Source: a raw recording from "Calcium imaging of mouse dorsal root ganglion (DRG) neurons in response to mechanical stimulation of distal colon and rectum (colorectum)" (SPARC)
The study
Colorectum, spinal nerves and attached T12 to S1 ganglia are kept alive ex vivo. The collection was made to characterise how colorectal afferents respond to mechanical stimuli (distension, mucosal shear) and chemical stimuli (acidic hypertonic solution, inflammatory soup), and where their cell bodies lie in the DRG.

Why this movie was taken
It is one recording of many, not chosen for its content. It shows the S1 ganglion of a female mouse (25.1 weeks, saline group). VGLUT2 sensory neurons express GCaMP6f (brighter when calcium rises); only a small share serve the colon. The stimulus, inferred from the file name, is probably graded distension, 15 to 60 mmHg; onset times are not recorded. Top: widefield fluorescence, reduced in size. Bottom: same field, aligned, each spot's rise over baseline relative to its surroundings (black none, white 4%), lightly smoothed. It hides field-wide changes; focus shifts, movement or debris can light it up, and rings or crescents during shifts are probably dust. One frame in 12 of 2100 was kept (175), so brief events may be missed. No time stamps; complete recordings last about 30 to 35 s. Scale unknown.

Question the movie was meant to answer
Do any neurons in this ganglion change calcium during the recording, and if so which and when?

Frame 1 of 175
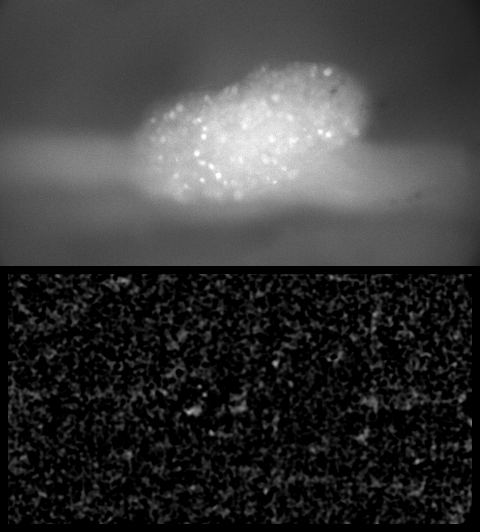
The S1 ganglion holds the cell bodies of sensory neurons whose axons run both out to the pelvic organs, skin and muscle and centrally to the spinal cord. It appears as a swelling packed with round somata on a paler band of nerve or root. When distension stretches the colorectal wall, mechanosensitive endings depolarise and fire. Spikes reaching the soma open voltage-gated calcium channels, and GCaMP6f brightens within a fraction of a second, then fades more slowly as calcium is cleared. Graded pressure, if that is the stimulus, should recruit the few colonic afferents here, low-threshold cells first and high-threshold cells at stronger stretch.

For now the ganglion looks largely quiet. Dozens of somata stand out in the raw image, but steady brightness reflects GCaMP level, depth and focus as well as resting calcium, so the brightest cells are not necessarily active. The rise map is mostly noise. Faint small spots coincide with several bright somata on the left and one in the upper middle; these may be slightly raised calcium or slight misalignment, and one frame cannot decide. Broader patches, including some at the ganglion's edge and over the nerve, are less cell-like, and a ring sits at a dark speck, probably debris. No clear response is established yet.

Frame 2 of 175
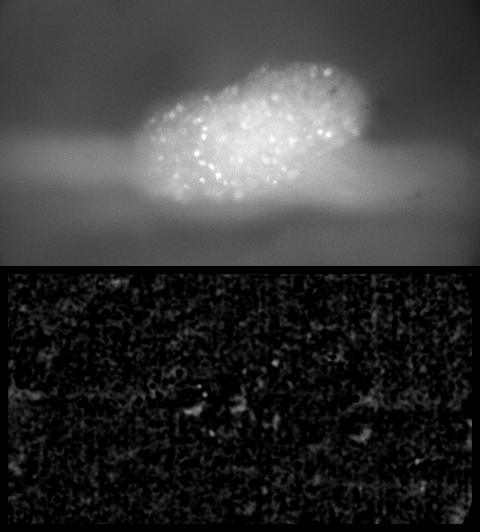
No neuron shows a clear new calcium rise over this interval. The ganglion still looks at rest, either because distension has not begun or because no colonic afferent in focus has fired enough to register.

The few somata that were faintly raised, several on the left and one in the upper middle, hold about the same level while the background noise changes around them. Their signal is therefore not random noise, but it need not be firing. If the whole recording lasts about 35 s, these frames are only about 0.2 s apart, and a GCaMP6f transient in a soma could outlast that. Two bright somata near the upper left margin appear instead as dark centres with faint rims, which suggests a slight focus or position offset and makes that a real alternative for the raised cells too. The diffuse patches, including the one over the nerve, also persist without a cell-like shape, so they are probably not neuronal responses.

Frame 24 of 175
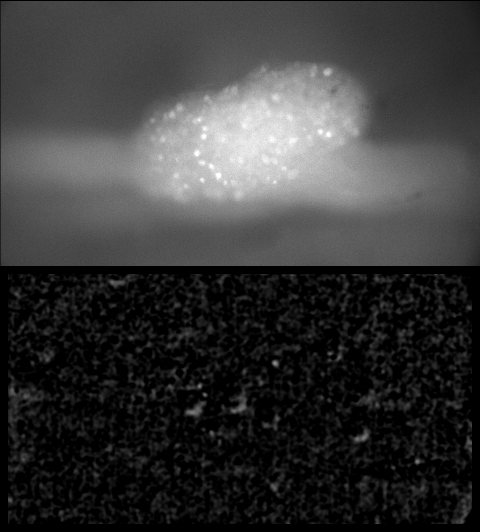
The S1 ganglion stays still and quiet for most of this interval, then starts to be pulled out of its resting position in the last one or two sampled frames, about 4.6 s in if the recording lasts 35 s. No neuron begins a calcium response with the pull. The shift is a small fraction of a soma's diameter, but two other recordings of this ganglion at other focal depths start to shift within about two sampled frames of the same point. Chance bath flow would not repeat like that, so a timed stimulus, probably the first distension step tugging the attached nerve, is the better guess. Pressure itself is not recorded.

The upper-middle soma keeps its faint rise almost unchanged until then. A single GCaMP6f transient should have decayed noticeably by now, so this cell either has sustained calcium entry, perhaps from low ongoing firing, or sits at a slightly different focus than in the baseline. The weakly raised somata on the left dim only a little, and the rims around two neurons at the upper left margin fade too, which movement explains better than calcium clearance. The patches now look more like fixed crescents, which favours dust over neuronal activity.

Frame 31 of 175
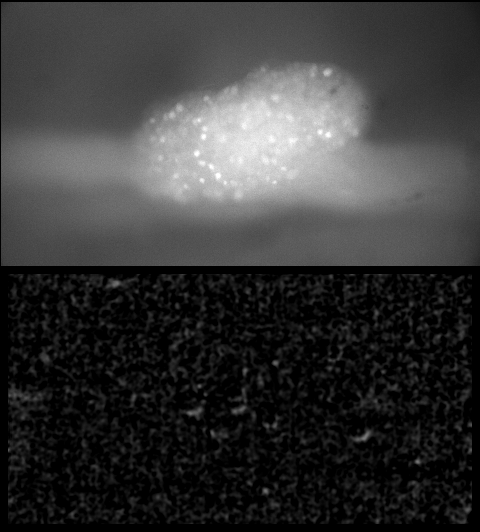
The S1 ganglion is still being drawn slowly out of place, and its somata change with that movement rather than by firing. This is about the first 1.5 s of what is probably the first distension step.

The upper-middle soma's faint rise falls by about 1%, and several raised somata in the ganglion's left half dim with it. Over the same frames, somata around the ganglion's rim brighten by roughly 1%. Calcium clearance in the central cells could explain the dimming alone, but not a matching gain at the rim. A dome-shaped ganglion moving through the focal plane would do both, as cells on its top blur while deeper cells on its sides sharpen. Low-threshold colonic afferents recruited by mild stretch should brighten as single somata over and above this shared pattern, and none does, so any in focus are silent or fire too little to register.

The crescents in and beside the ganglion dim slightly but keep their shape, again favouring dust. A faint spot below the ganglion lies outside the soma-packed region, and another over the nerve coincides with a dark speck, so neither is likely to be a neuron.

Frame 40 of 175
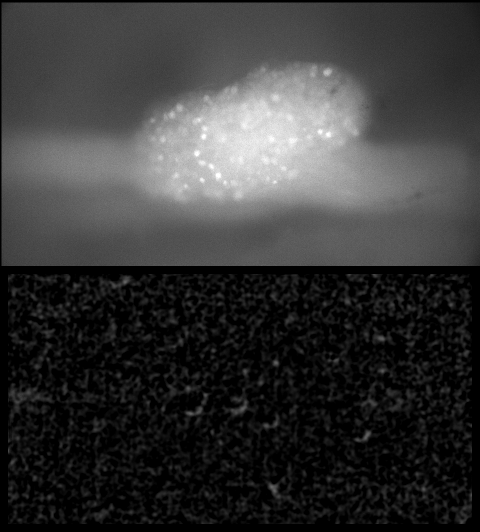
The S1 ganglion stays displaced and creeps a little farther, about 8 s into the recording if it lasts about 35 s, and no neuron begins a calcium response. Roughly 3.5 s of the first probable distension step have passed, long enough for repeated spikes in a low-threshold afferent to sum into a visible GCaMP6f rise.

The upper-middle soma goes on dimming, though more slowly than before, while rim somata brighten slightly. The continuing fade matches the slow drift of the tissue, so it is poor evidence that calcium is being cleared or that the cell had been firing.

The most noticeable change is a V-shaped patch that strengthens below the ganglion, outside the soma-packed region, so it is probably moving debris rather than a neuron. New faint spots just beyond the ganglion's right end also lack somata, while the crescents persist.

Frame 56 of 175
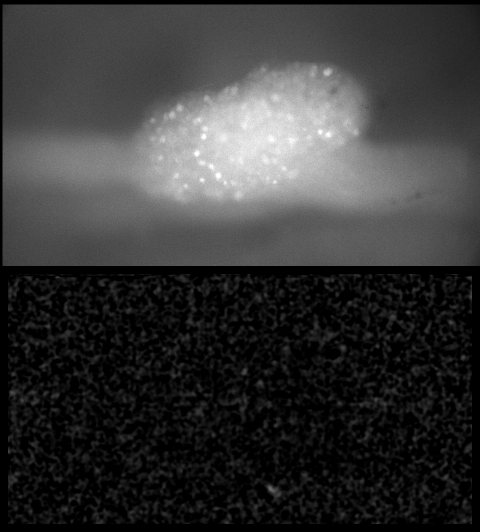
The S1 ganglion relaxes part of the way back, then is pulled again and farther, and no neuron starts a calcium response with either movement. The first pull ends about 9.5 s in (if the recording lasts 35 s), having lasted close to 5 s. The release holds for about 1.6 s and a second pull begins at about 11 s. An earlier study with this kind of preparation used 5 s distension steps of 15, 30, 45 and 60 mmHg [PMC6513768], so these are probably the end of the first step and the start of the second, passed to the ganglion through its nerve.

The crescents sharpen during the release and vanish in the last frame, just as the tissue jumps. The map is lightly averaged in time, so old and new positions cancel there; the blank does not mean a return to baseline position.

The upper-middle soma brightens slightly with the release and drops with the second pull, while rim somata do the opposite. GCaMP6f could decay that fast if firing stopped, but a shift in focus explains both groups at once. This weakens low ongoing firing in that cell. The patch below the ganglion remains, without a soma to explain it.

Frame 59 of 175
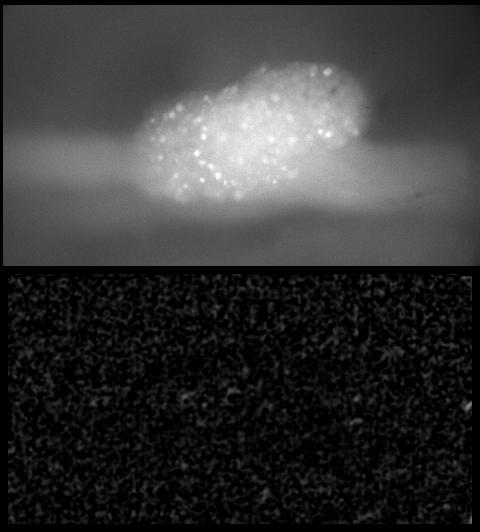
The S1 ganglion is now held in its second pull, about 0.8 of a small soma's diameter from where it started and about 12 s in if the recording lasts 35 s. No neuron shows a convincing calcium response. The crescents inside the ganglion and at its lower right edge reappear facing the other way, because the tissue has crossed to the far side of its average position relative to fixed dust. Their curved shapes do not match somata.

One faint spot lies over a bright soma at the ganglion's right margin. This cell brightens by nearly 2% in the same step, which a short burst of spikes could do. However, other rim somata brighten with it and the upper-middle soma dims by more than 1%, so a focus change across the ganglion's curved surface is likelier. It would need to rise or decay independently of the other rim cells to count as a response.

If this is the 30 mmHg step, it should already be strong enough for many high-threshold afferents, but none in focus gives a separate signal. The patch below the ganglion fades, and a new one appears at the field's edge, beyond the soma-packed region.

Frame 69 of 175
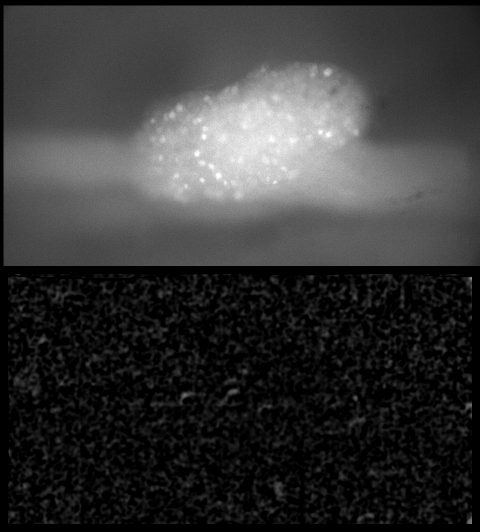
The S1 ganglion stays in its displaced position, and still no neuron starts a calcium response, about 14 s in if the recording lasts 35 s. If the second pull marks a distension step, about 2.5 s of it have passed. Any colonic afferents in focus are therefore below threshold or too weakly active to register.

The soma at the right margin gives no support for firing. It holds about the level it reached with the pull, without the steady build-up expected if distension were driving repeated spikes or the smooth decay expected after a burst. A few isolated spikes could still be hidden in the noise.

The crescents inside the ganglion persist and sharpen slightly, as expected while the tissue is held away from its average position relative to dust. The patch below the ganglion weakens and returns while moving sideways relative to the aligned tissue. A neuron's soma would stay fixed among its neighbours, so this is probably drifting debris. Faint new spots toward the left lie beyond the soma-packed region and are unlikely to be neurons.

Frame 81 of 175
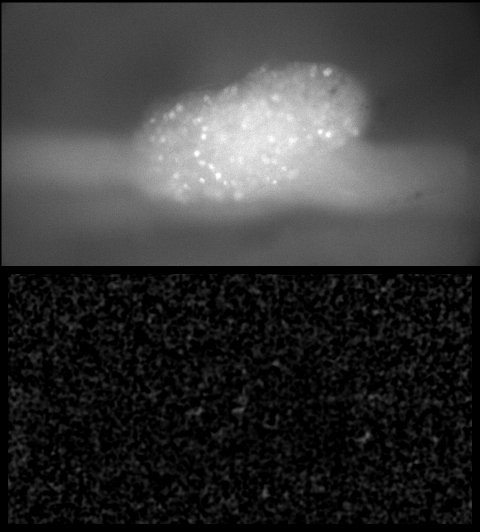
The S1 ganglion is released from its second pull, and no neuron starts a calcium response during the pull or at its end, about 16 s in if the recording lasts 35 s. The pull lasted close to 5 s, as long as the first, which again fits timed distension steps better than bath flow. The tissue slides only part of the way back to where it began, as a viscoelastic nerve and gut might after stretch.

The crescents inside the ganglion hold, then reappear within about 0.4 s on their opposite sides, and the bright mark over the nerve at the ganglion's lower right edge flips the same way. Somata clearing calcium would dim in place, each at its own rate, so this shared reversal favours tissue displaced relative to fixed dust.

The right-margin soma dims by more than 1% in that step while the upper-middle soma brightens by about 2%. An afferent that stopped firing could dim, but the opposite change in the other cell points to focus. The patch below the ganglion wanders back the way it came, as drifting debris would.

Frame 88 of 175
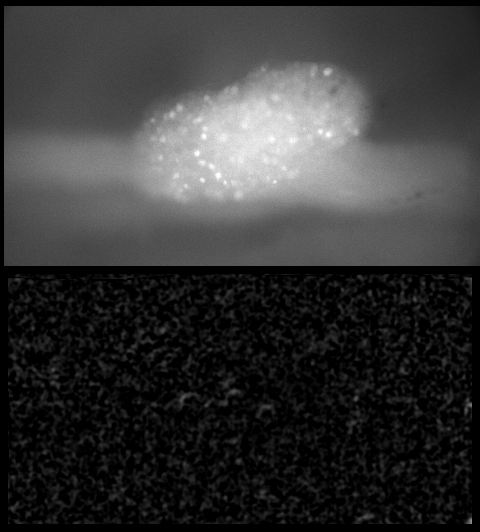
The S1 ganglion is pulled a third time, at about 17.5 s if the recording lasts 35 s, after a release of about 1.4 s. No neuron starts a calcium response. The pull carries the tissue farther than the second did, to about one small soma's diameter from where it started. Pulls that repeat at equal spacing and grow are what rising distension steps would produce through the attached nerve, although pressure is not recorded.

The curved marks inside the ganglion sharpen, weaken together, then reappear on their opposite sides at the last sampled step, as expected for tissue passing fixed dust. Somata clearing calcium would dim in place.

Two cells follow the same movement. The upper-middle soma is raised by about 1% during the release and drops at the jump, whereas a faint spot returns at the right-margin soma with it. Signals that depend on tissue position in opposite directions are poor evidence of firing, though a few spikes could hide beneath them.

A diffuse patch over the nerve at the field's left edge comes and goes without a soma. No recruitment of a colonic afferent is visible at the start of this pull.

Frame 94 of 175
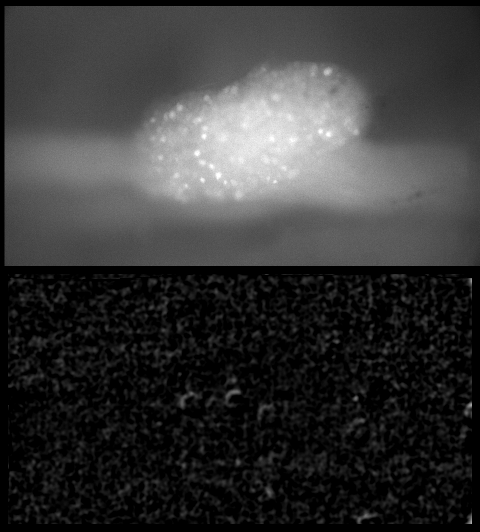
The S1 ganglion is held in its third pull, about 19 s in if the recording lasts 35 s, and no neuron shows a convincing calcium response. The soma at the right margin is the most visible cell. Its spot becomes compact within about 0.2 s of the pull and then holds for roughly another second, at a level about 1.5% above that during the release. Repeated spikes could sustain GCaMP6f at such a plateau, and distension would be a reason to fire.

However, other rim somata, including one at the lower margin, step up by about 1% with it, while the upper-middle soma steps down by about 2%. The crescents also sharpen over the same frames and hold. Cells on the ganglion's sides coming into focus as its top leaves focus would explain all of this, so a change of focus is the likelier cause. Firing would be favoured only if this soma rose or decayed on its own.

A weak ring appears briefly near the dark speck in the ganglion's upper right and fades, which fits debris or dust better than a neuron.

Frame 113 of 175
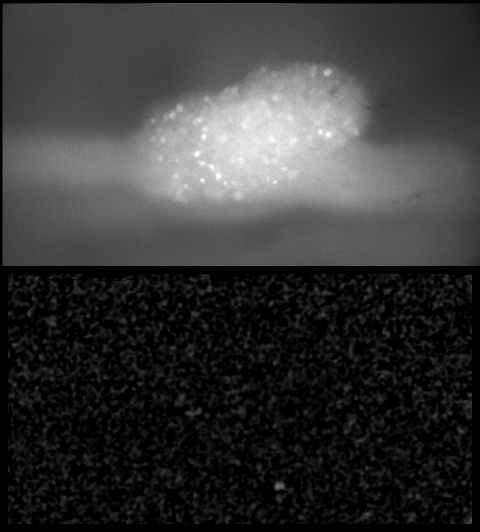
The S1 ganglion is released from its third pull, again after close to 5 s, and shows no neuron with a convincing calcium response, about 22.5 s in if the recording lasts 35 s. Three pulls of equal length now make timed distension the best explanation for the movement.

The right-margin soma holds a flat level through the rest of the pull, without building or decaying, then loses about 1.5% at the release. GCaMP6f could lose such a small signal that quickly if spiking stopped, but the upper-middle soma gains about 2% in the same step. Focus moving back toward the ganglion's top explains both, and an afferent switching off explains only one.

The crescents blank out in the final frame because the lightly averaged map mixes the positions before and after the jump. The tissue has in fact come back only part of the way, to about half a soma's diameter from its starting position, so the blank is not a clean view of a resting ganglion. The patch below the ganglion has wandered sideways again, which supports drifting debris.

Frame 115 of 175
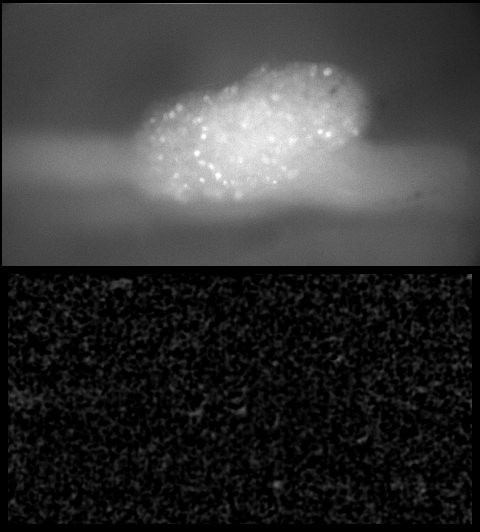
The S1 ganglion rests in its partly released position, about 23 s in if the recording lasts 35 s, and no neuron starts a calcium response. The tissue does not shift again here. Crescents inside the ganglion and near its lower right edge become visible, now facing the opposite way from those seen during the pull, simply because the blank around the jump has passed.

The upper-middle soma regains about 1%, while the right-margin soma sits slightly below its baseline. A few spikes could produce such a small rise in the upper-middle cell, and firing just after a distension step is possible. But this cell has gained at each release and lost at each pull, so its focus is the better explanation.

Diffuse patches appear over the nerve at the field's left edge and in the empty area above the ganglion, where no somata are visible, so neither suggests a recruited afferent. The patch below the ganglion weakens.

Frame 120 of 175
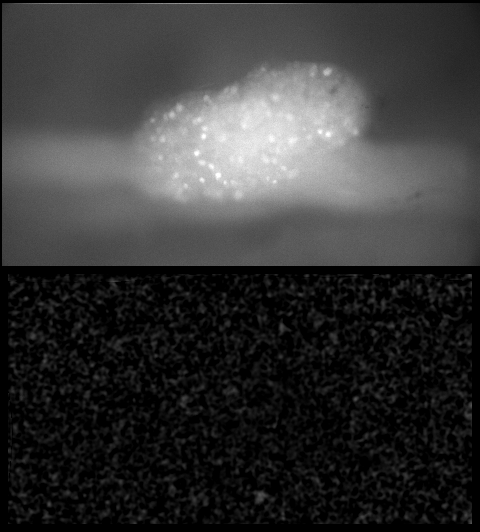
The S1 ganglion stays in its partly released position through this second, about 24 s in if the recording lasts 35 s, and no neuron starts a calcium response. If the pulls mark distension steps, this is a gap between them, when mechanosensitive endings should be unloaded and an afferent that had fired should be clearing calcium. No soma shows such a decay of its own; the upper-middle soma keeps only a small rise that fades slowly.

The crescents hold, then vanish in the last frame together with the diffuse patch over the nerve. The ganglion has not moved by then, so this is not a return to baseline position, and marks on dust, nerve and cells going out at once is not calcium clearance. The lightly averaged map can blank them in this way.

A faint blur near the somata at the upper left margin lasts only two or three sampled frames and is too diffuse to assign to a cell. A small spot at the ganglion's upper edge appears for about 0.6 s, but it lies just outside the edge and is no stronger than the largest chance flickers elsewhere, so it is unlikely to be a neuron.

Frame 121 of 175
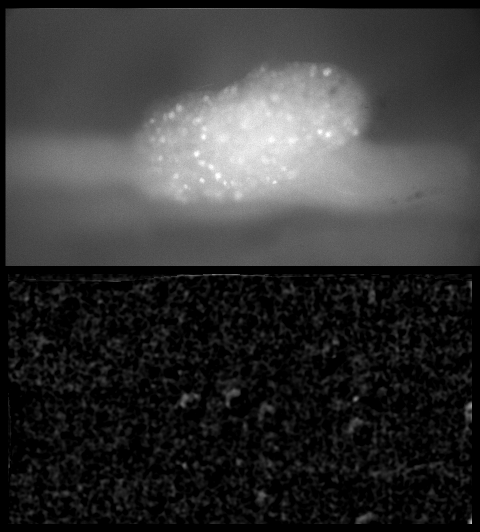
The S1 ganglion is pulled a fourth time, in a single sampled step at about 24 s if the recording lasts 35 s, and no neuron shows a convincing calcium response. This is the farthest pull yet, about 1.3 small soma diameters from the start, and it comes after a gap of about 1.6 s like the others. If the steps are graded as the file name suggests, this would be the strongest, when high-threshold afferents should fire most. Three crescents inside the ganglion and one by its lower right edge reappear on their opposite sides, as tissue displaced past fixed dust would produce.

The right-margin soma regains its compact spot in the same step. GCaMP6f can rise this fast after a burst of spikes, but other rim somata rise with it and the upper-middle soma drops by about 2%, so a change of focus is again likelier.

The small spot at the ganglion's upper edge is lost, as chance flicker would be. A thin streak over the nerve follows dark specks and the nerve's lower border, so it is probably displacement or focus of these structures rather than axonal calcium.

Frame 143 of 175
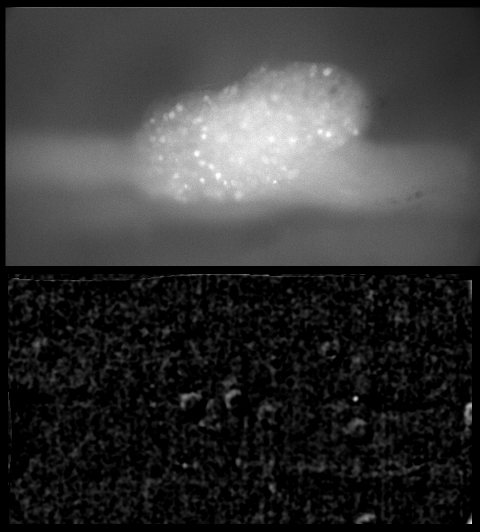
The S1 ganglion is held at its farthest displacement for more than 4 s, to about 28.6 s if the recording lasts 35 s, and no neuron shows a calcium response separable from the movement. This is probably the strongest distension step, so any high-threshold colonic afferent in focus has had time to fire repeatedly.

The right-margin soma brightens slowly, but only by about 0.7% after its initial jump. Repeated low-rate spiking could sum into such a rise, as calcium enters faster than it is cleared. However, the upper-middle soma dims slightly over the same period, and weak spots lie over two somata near the lower margin, which stepped up with the pull. The ganglion also creeps by a fraction of a soma's diameter while held. A slow change of focus, with the rim sharpening as the top blurs, accounts for all of these, so this is weak evidence for firing.

The crescents sharpen in the first half second and then mostly hold, and the ring near the dark speck is clearer, both expected while the tissue is held away from its average position.

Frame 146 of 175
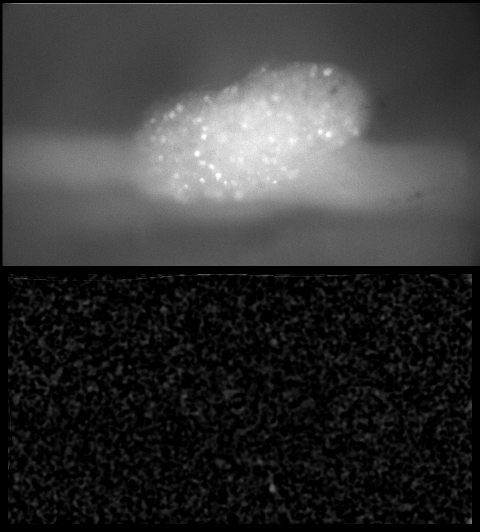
The S1 ganglion is released from its fourth pull, which again lasted close to 5 s, and shows no neuron with a convincing calcium response, about 29 s in if the recording lasts 35 s. The tissue comes back only part of the way, to about half a soma's diameter from where it started.

The right-margin soma loses 2 to 3% over this release, mostly within two sampled frames, and its image becomes dimmer and softer, which fits loss of focus. An afferent falling silent as pressure drops would also dim at this moment, and GCaMP6f can fall quickly after only a few spikes. But the upper-middle soma brightens by about 2% over the same frames, so one movement of the focal plane explains both cells. A little firing could still have ridden on that offset.

The crescents, the dark speck's ring and the weak spots over two lower-margin somata go out together because the lightly averaged map mixes positions before and after the jump. The patch below the ganglion survives, consistent with separate debris.

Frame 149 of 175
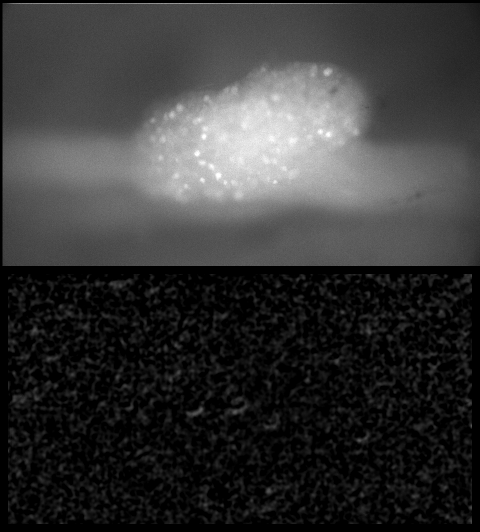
The S1 ganglion rests in its partly released position, about 30 s in if the recording lasts 35 s, and no neuron starts a calcium response. The tissue has not shifted again. The crescents inside the ganglion and near its lower right edge return within a few tenths of a second, facing the opposite way from those seen during the pull, as expected once the blank around the jump has passed. Separate afferents would brighten as whole somata, each at its own threshold, not as thin arcs switching on together.

The right-margin soma stays in the background. Its spot was seen when the crescents faced the other way, so its absence now matches the released position. An afferent that had fired for seconds might show a calcium tail here, but no residual signal is left in this cell.

A faint blur returns near the ganglion's dark speck, fitting debris or dust, while the patch below the ganglion weakens. With four pulls over, no soma in focus shows an after-discharge.

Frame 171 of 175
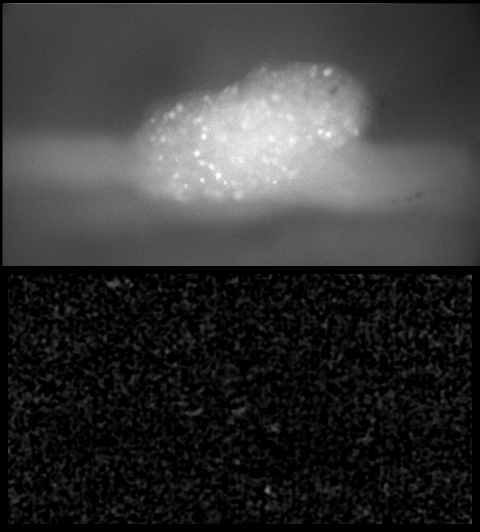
The S1 ganglion still shows no neuron starting a calcium response, about 34 s in if the recording lasts 35 s. Over these last 4 s or so, the tissue drifts slowly rather than jumping, and no fifth pull comes, in keeping with four distension steps followed by rest. The ganglion does not return to its starting position. The crescents inside it dim gradually but unevenly, and the lowest one is nearly lost, then returns as a weak, blunter spot. Somata lie near that spot, so a little firing cannot be excluded, but it occupies the old crescent's place and barely exceeds the flicker.

The right-margin and upper-middle somata stay close to baseline and change slightly in opposite directions, as with earlier drift. Sustained firing during the probable distension steps should have summed into a whole-cell GCaMP6f signal lasting seconds, and none has appeared independently of movement. Any colonic afferents in focus were therefore probably silent or only weakly active, although brief transients, deeper cells and field-wide changes could be missed. The patch below the ganglion still hovers over no soma.

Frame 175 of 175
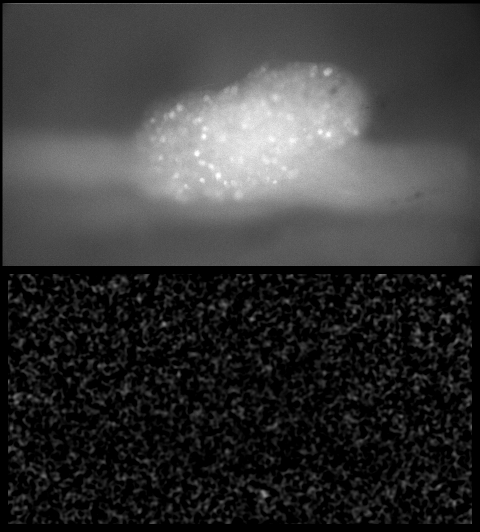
The S1 ganglion reaches the end of the recording with no neuron starting a calcium response. The weak spot among the lower somata dims within about 0.4 s while the two neighbouring crescents persist, but it was so close to the flicker that this is poor evidence of calcium clearance. The last frame's flicker is stronger everywhere, including where there is no tissue, as it was in the first frame, probably because less time averaging is possible at the ends. The crescents are lost in it; the tissue itself does not move.

Across the recording, no soma shows a rise and decay independent of movement. The right-margin soma was the most visible candidate, but it brightened with each of the last three pulls together with other rim somata, while the upper-middle and other central somata dimmed. The four pulls, each close to 5 s, probably mark the distension steps, so a stimulus was probably delivered. Colonic afferents in focus were probably silent or too weakly active to register, though few colonic cells in view, brief spikes between sampled frames, or deep responses remain possible. Silence here does not show that the ganglion lacks distension-sensitive neurons.

